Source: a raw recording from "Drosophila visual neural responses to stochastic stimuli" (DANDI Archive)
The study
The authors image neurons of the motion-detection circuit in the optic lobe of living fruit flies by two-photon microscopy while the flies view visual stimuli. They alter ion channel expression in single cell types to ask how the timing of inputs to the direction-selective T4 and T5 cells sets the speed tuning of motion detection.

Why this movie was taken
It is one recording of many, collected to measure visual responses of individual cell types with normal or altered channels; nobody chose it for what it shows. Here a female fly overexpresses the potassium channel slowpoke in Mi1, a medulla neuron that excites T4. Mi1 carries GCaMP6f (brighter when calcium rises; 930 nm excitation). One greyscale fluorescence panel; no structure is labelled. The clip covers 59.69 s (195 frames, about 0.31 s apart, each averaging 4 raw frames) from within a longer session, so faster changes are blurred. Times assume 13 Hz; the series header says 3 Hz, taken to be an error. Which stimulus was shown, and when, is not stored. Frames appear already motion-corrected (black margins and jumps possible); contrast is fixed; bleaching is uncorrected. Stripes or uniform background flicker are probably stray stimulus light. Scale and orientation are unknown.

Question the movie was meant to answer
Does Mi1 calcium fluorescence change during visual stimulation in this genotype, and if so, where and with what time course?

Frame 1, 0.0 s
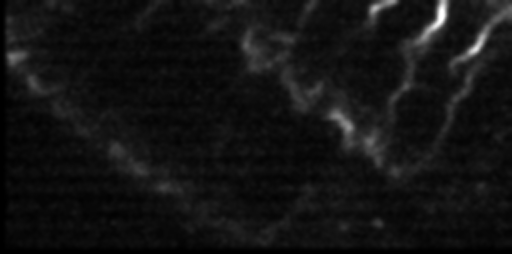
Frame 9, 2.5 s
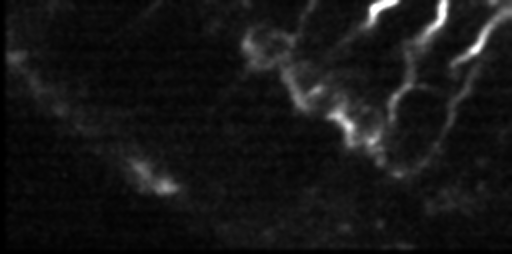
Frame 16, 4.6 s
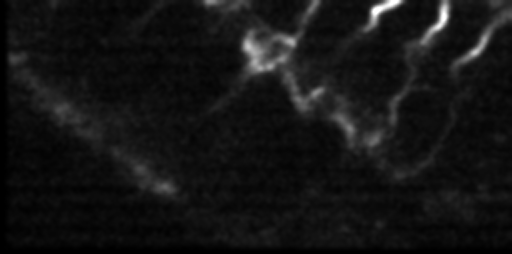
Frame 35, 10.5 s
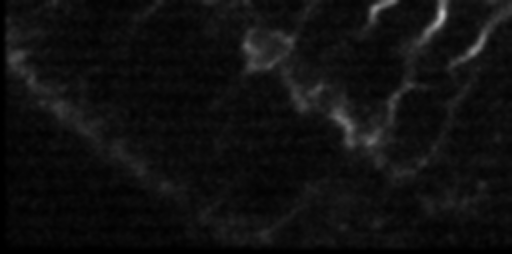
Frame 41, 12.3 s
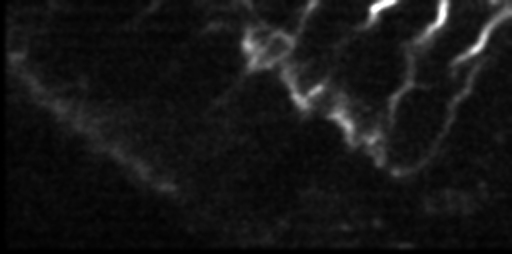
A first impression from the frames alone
The farther-layer stretch that appears to face the light-activated columns goes down in the light while those columns go up. Seen: when striping is present the clumps and V brighten and the extension beyond the farther band's end disappears. When striping stops the reverse happens, in every cycle. Thin strands between the layers (about 10 s and 47-50 s) and the process leaving the loop share one oblique direction. Extending that direction from the V and clumps lands on the extension, not on the hotspot that brightens in the light. Known: one Mi1 cell arborises in M1, M5 and M9-10, so both arbors of a column should depolarise together. Inference: either a deep Mi1 compartment carries opposite-sign calcium (local presynaptic inhibition or a locally acting potassium conductance), or these arbors belong to other columns with opposite contrast or surround inhibition, or the deep ends leave focus. The pairing is extrapolated by eye, so compartment opposition is the least secure reading.

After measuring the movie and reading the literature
Neighbouring Mi1 columns probably respond oppositely
In this fly's visual system one stretch of the deeper layer dims about every ten seconds when nearby shallower branches brighten, and faint connecting fibres suggest that the dimming stretch belongs to neighbouring cells, although no cell could be followed from end to end in this movie.

Each Mi1 cell runs as a column through the medulla, with arbors in M1, M5 and M9/10 (established knowledge). The near band is probably M5 and the far band M9/10, judged from the other movies (inference). The reader saw the deep extension dim when the clumps brighten and wondered whether one cell carries opposite calcium at its two ends.

First the limits. No column in this movie can be followed end to end, the clumps' own deep arbor was not found, and there is no z-stack, red marker or stimulus record. The choice between one cell and neighbouring cells is therefore indirect.

The alternation is real in this fly. In 12 of 12 half-cycles the extension, the x115 spot and the far-left spot are lower with striping, while the clumps and the middle axon are higher. V, loop, x145 and hotspot do not separate. Averaging four raw frames and cutting out one minute blur fast events and hide the stimulus, but cannot create opposite signs in adjacent structures. Motion correction and a single optical plane could mimic dimming through drift. Two bright spots keep their width and all amplitudes stay within 5%, but two dimmer spots change width slightly and the far left has no such spot.

Two faint strands climb from the extension towards the V and the clumps. Both carry the extension's sign over their lower length, then fade to no measurable signal. Where they point, two small patches also brighten when striping stops. Chosen in one half of the movie, both hold in the other half (within-epoch partial r 0.56-0.61, at least the 99.8th percentile of the near band). They survive local haze subtraction, narrowly. Against this, patch B follows the V as much as the extension before that correction, and a few other near-band points score as high.

Within epochs, V and clumps do not oppose the extension, while V and loop rise and fall with the hotspot (r about 0.6). In other flies 4 of 4 traceable columns, in 3 movies, covary from near arbor to far arbor after other arbors are regressed out (0.50-0.86). One of those movies has no stimulus cycle, and in other3 everything falls together, so these test covariation more than polarity.

I conclude, at about 82%, that the extension belongs to neighbouring Mi1 columns of opposite sign. The cause, whether local contrast, adaptation or surround, is untested. Mixed signs also occur in 2 of 5 other movies, one without slowpoke manipulation. The nearest paper opened, PMC6079023, already shows deep Mi1 calcium falling below rest under inhibition. The source paper could not be opened.

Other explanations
1. Opposite calcium sign in two compartments of one Mi1 (about 6%). For: raw r -0.37 between extension and clump 1; strands aim at V and clumps and fade before them. Against: patches of the extension's sign at those points, no within-epoch opposition, 0 of 4 traced columns opposed elsewhere.
2. Deep ends leave focus with the stimulus (about 6%). For: spots shift 0.4-0.8 px, the two dimmer spots change width slightly, band texture changes. Against: two bright spots keep width, all amplitudes change by 5% or less, and opposite signs lie side by side in the near band. No fiducial spot lies at the far left, so a local tilt there is untested.
3. Stray light, background subtraction or motion correction (about 2%). Dark background is 9.22 on and 8.95 off; flank-subtracted strands and patches show the effect.
4. Slowpoke-specific effect on polarity (about 4%). Mixed signs also occur with para RNAi and decreases with slo RNAi, but no unmanipulated fly was available.

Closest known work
Nearest: PMC6079023 (opened, passages): Mi1 depolarises to light increments and hyperpolarises to decrements, and its calcium in M8-10 falls below rest when L1 is driven. Same: a deep Mi1 arbor can dim through ordinary inhibition of the cell. Differs: ex vivo optogenetics, pooled ROI, no neighbouring columns compared.
PMC6845231 (opened, passages): Mi1 ON calcium responses to 5 s full-field flashes; glutamate input in M1, M5 and M9/10. Same: cell and layers. Differs: uniform flashes; no opposite-sign columns in the passages read.
PMC8371135 (opened, passages): contrast-opponent receptive fields in Tm9 and CT1. Same: sign depends on position. Differs: other cells.
PMC7655108 (not opened; abstract start): channel localisation in motion-sensing neurons; a lead only.
Left as new: only that rising and falling structures coexist in single fields of Mi1 in 3 of 6 flies (main movie included); small, and expected for a stimulus with spatial structure.

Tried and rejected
NMF and phase-correlation registration failed on library versions; spot fits replaced the latter. A circular-shift null on the raw cycle is uninformative for a periodic signal: it gave ranks of 0.227 for the extension, 0.072 for x115 and 0.134 for far-left, not significant, against 0.041 for clumps. I rely instead on half-cycle separation and epoch-demeaned r. The upper left strand (250-275, 140-117) gave near-zero to weak r (about 0.2 with the extension), so it neither supports nor refutes the link. In other4 a rising near arbor faces falling deep band; one strand correlates positively with a deep spot near (305,215), but the blue band is not on a traced strand; not counted.

